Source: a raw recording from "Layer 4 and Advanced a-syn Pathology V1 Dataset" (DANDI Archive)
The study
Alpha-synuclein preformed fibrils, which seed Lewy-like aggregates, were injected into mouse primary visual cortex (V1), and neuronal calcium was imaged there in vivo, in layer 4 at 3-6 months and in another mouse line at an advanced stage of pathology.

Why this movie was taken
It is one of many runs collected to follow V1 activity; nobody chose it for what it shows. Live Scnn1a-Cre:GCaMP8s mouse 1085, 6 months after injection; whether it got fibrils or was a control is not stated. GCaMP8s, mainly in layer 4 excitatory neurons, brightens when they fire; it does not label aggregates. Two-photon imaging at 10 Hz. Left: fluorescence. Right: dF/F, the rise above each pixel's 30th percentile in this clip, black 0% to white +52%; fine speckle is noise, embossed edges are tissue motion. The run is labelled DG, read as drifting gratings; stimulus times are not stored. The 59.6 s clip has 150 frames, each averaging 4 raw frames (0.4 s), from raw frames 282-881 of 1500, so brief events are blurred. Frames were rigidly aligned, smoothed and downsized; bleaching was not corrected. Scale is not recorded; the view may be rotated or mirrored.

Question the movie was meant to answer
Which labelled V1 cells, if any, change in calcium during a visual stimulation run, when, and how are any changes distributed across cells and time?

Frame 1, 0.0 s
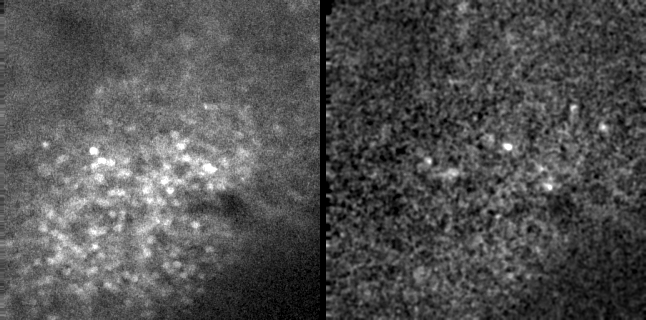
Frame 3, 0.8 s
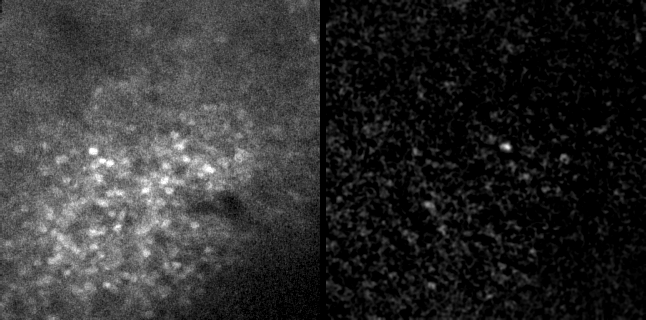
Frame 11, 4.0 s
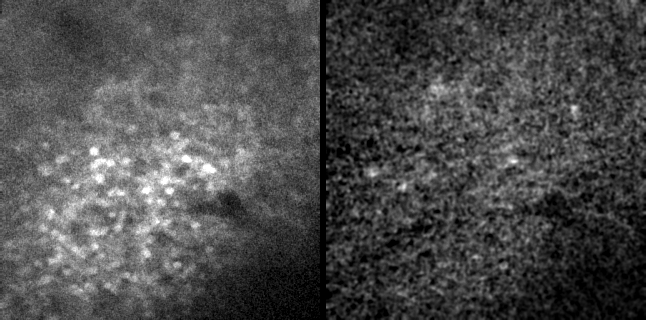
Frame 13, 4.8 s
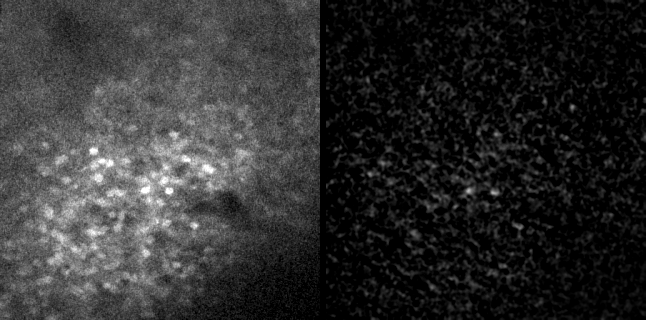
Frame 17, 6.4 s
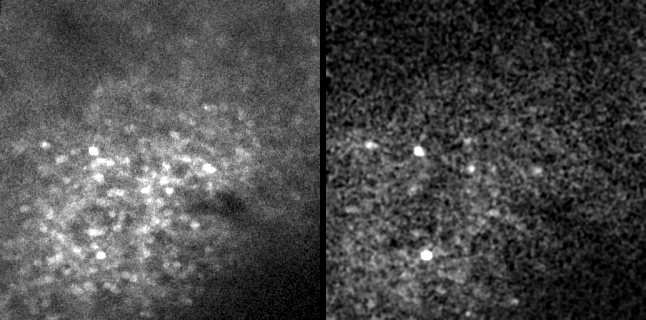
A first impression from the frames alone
One cell fires late in each 4 s cycle, often as the diffuse signal falls. The notes record the rhythm but not this phase offset. In the frames the diffuse signal is strong at 14.8-15.2, 23.6, 35.2 and 39.2 s. The cell stands out at 16.4, 24.0, 35.6 and 40.0 s, several times when the haze has already dropped. It also rises at 28.0 s against almost no background (notes). Its rises lie near multiples of 4 s. If neuropil carries the onset drive, this cell may prefer stimulus offset, respond after a delay, or be released from inhibition (inference). Firing in 13 of 15 cycles is notable in a circuit where grating responses usually depend on orientation.

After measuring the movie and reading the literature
One visual neuron fires late each stimulus cycle
In mouse visual cortex one cell brightened at the same late moment in 13 of 15 four-second cycles, about half a second after the diffuse glow around it; a few other cells do the same and others fire early, so it is probably an ordinary visual neuron with its own timing, although what the screen showed at that moment is not recorded.

First, what could not be tested: the 10 Hz frames, the stimulus times and this cell in a second run were not available. So the timing is shown only at 0.4 s and only relative to the haze, and its cause is open.

The cell is real, at x=247, y=108, a small spot beside a brighter resting cell. It rises every 4 s: power at that rhythm is 230 times the median, its locking is the strongest in the field, and wrong periods give nothing comparable. It crosses threshold in 13 of 15 cycle windows, missing 48 and 52 s, and in 2 of 90 off-phase frames.

The offset holds. Without subtraction the cell lags the field mean by 0.57 s (95% CI 0.35-0.83) and its annulus by 0.58 s. It peaks after the haze in 11 of 14 cycles, with it in 3, before it in none. 'As the haze falls' is partly right: the cell usually starts before the fall and outlasts it.

It is not simply slowed haze. A fixed 4 s template predicts held-out cycles with R2 0.70, the haze with free lags 0.41, and its peak times scatter less (SD 0.24 vs 0.59 s). One result goes against strict independence: after subtraction, cell and haze peak times correlate across 14 cycles (r 0.68, p 0.009), though not before subtraction (r 0.25, p 0.46). Motion explains 3%. Averaging four frames treats cell and haze alike and cannot make a lag between them (inference), and no soma pixel is clipped.

The cell is not unique. Of 10 qualifying locked cells here, 4 are late, 4 early and 2 neither. In another grating run of the same mouse, in a different field, 6 of 6 are late; in three other mice 3 of 8, 1 of 4 (with 2 early) and 0 of 1. The spontaneous run of the same mouse has none, although looser thresholds admit 2 spots. The criteria were chosen after seeing the data. The simplest account, an inference, is that the haze averages cells with different timing and this neuron sits at the late, reliable end.

Why it is late is untested. Stimulus end, a delayed response, an onset response or another trial-locked signal all fit; release from inhibition was not examined. Broad tuning follows only if orientation changes each trial. The nearest opened paper compares soma and neuropil responses in layer 2/3 (PMC5519560); about 90% of layer 4 cells respond to gratings and OFF and late responses are known. No source paper was found, and nothing can be said about synuclein. A confirmed but ordinary finding.

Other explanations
The first three are versions of the best explanation and split its 75%.
1. Response to stimulus end or return to grey: 35%. For: the haze ramps about 2 s and the cell fires in its last part and through its drop. Against: the cell's half-rise precedes the haze's half-fall by about 0.6 s. Needs stimulus times: not available.
2. Onset response, the ramp being anticipation, arousal or carry-over: 20%. For: short, low-jitter transients. Against: the ramp would have to precede the stimulus. Needs stimulus times.
3. Delayed response to part of the grating (drift phase, receptive field edge): 20%. Needs stimulus times and temporal frequency.
4. Other trial-locked signal (eye, pupil or body movement): about 15%. For: haze/cell peak-time correlation after subtraction. Untested, no behaviour recorded.
5. Neuropil bleed or slow indicator: under 5%. Against: held-out prediction and equal widths, 1.16 vs 1.21 s.
6. Motion, monitor light or averaging artefact: under 3%.
7. Lag made by local subtraction: rejected for this cell, whose raw trace lags.
8. Fibril effect: untestable; injection status is not stated.

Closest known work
Nearest: PMC5519560 (passages opened), two-photon neuropil and soma responses to gratings in mouse V1 layer 2/3; neuropil was more reliable than cells. Same: cell compared with surrounding neuropil. Differs: layer 2/3, and no fixed lag of single cells behind neuropil in the passages read. Left as new here: one layer 4-line cell tighter in time than the haze and about 0.6 s later, a single case.
PMC6971207 (opened): Scnn1a-Cre layer 4 somata and neuropil change oppositely with familiarity. Differs: amplitude, not phase in a cycle.
PMC4537103 (opened): late rebound responses after grating flashes; mentions known OFF responses. Differs: brief flashes; late LFP not evident for flashes over 200 ms.
PMC7092962 (opened): about 90% of layer 4 cells respond to gratings and tuning broadens with depth. Differs: no timing against neuropil.
PMC9072422 (opened): ON and OFF neurons in mouse V1. Differs: receptive-field mapping.
PMC8643497 (opened): hyperreactivity in somatosensory cortex of fibril-seeded mice. Differs: region and stimulus.
PMC13585280 (opened): response dynamics vary continuously across V1 populations. Differs: electrophysiology.

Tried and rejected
Residual motion (3% of variance). Additive monitor light. Neuropil bleed or slow filtering. Subtraction making the lag. Chance among places. Wrong-period control: at T>4, ratio>1.5, 0 qualifying cells at 3.2, 3.6, 4.4 and 4.8 s in every movie except 1 in rec_16239116 at 4.8 s. Display limits: no clipped soma pixels; excluding dark clipped pixels leaves the lag at 0.56 s. Averaging and excerpting: four-frame averaging is the same for cell and haze so cannot create a lag between them, and row-scan delay is under 0.1 s (inference); it blurs the size of the lag. The excerpt covers 60 of 150 s, so stability over the run is unknown. Growth of the lag over the clip: not supported, first vs second half 0.43 vs 0.72 s, CI of difference -0.20 to 0.88. Re-finding the cell in the other runs of this mouse: alignment correlates at 0.09, no better than mirrored controls. Using recording start as stimulus phase: haze phase differs between runs (3.69, 2.81, 0.33, 3.13, 0.51 s modulo 4 s). One registration script failed and was rewritten.

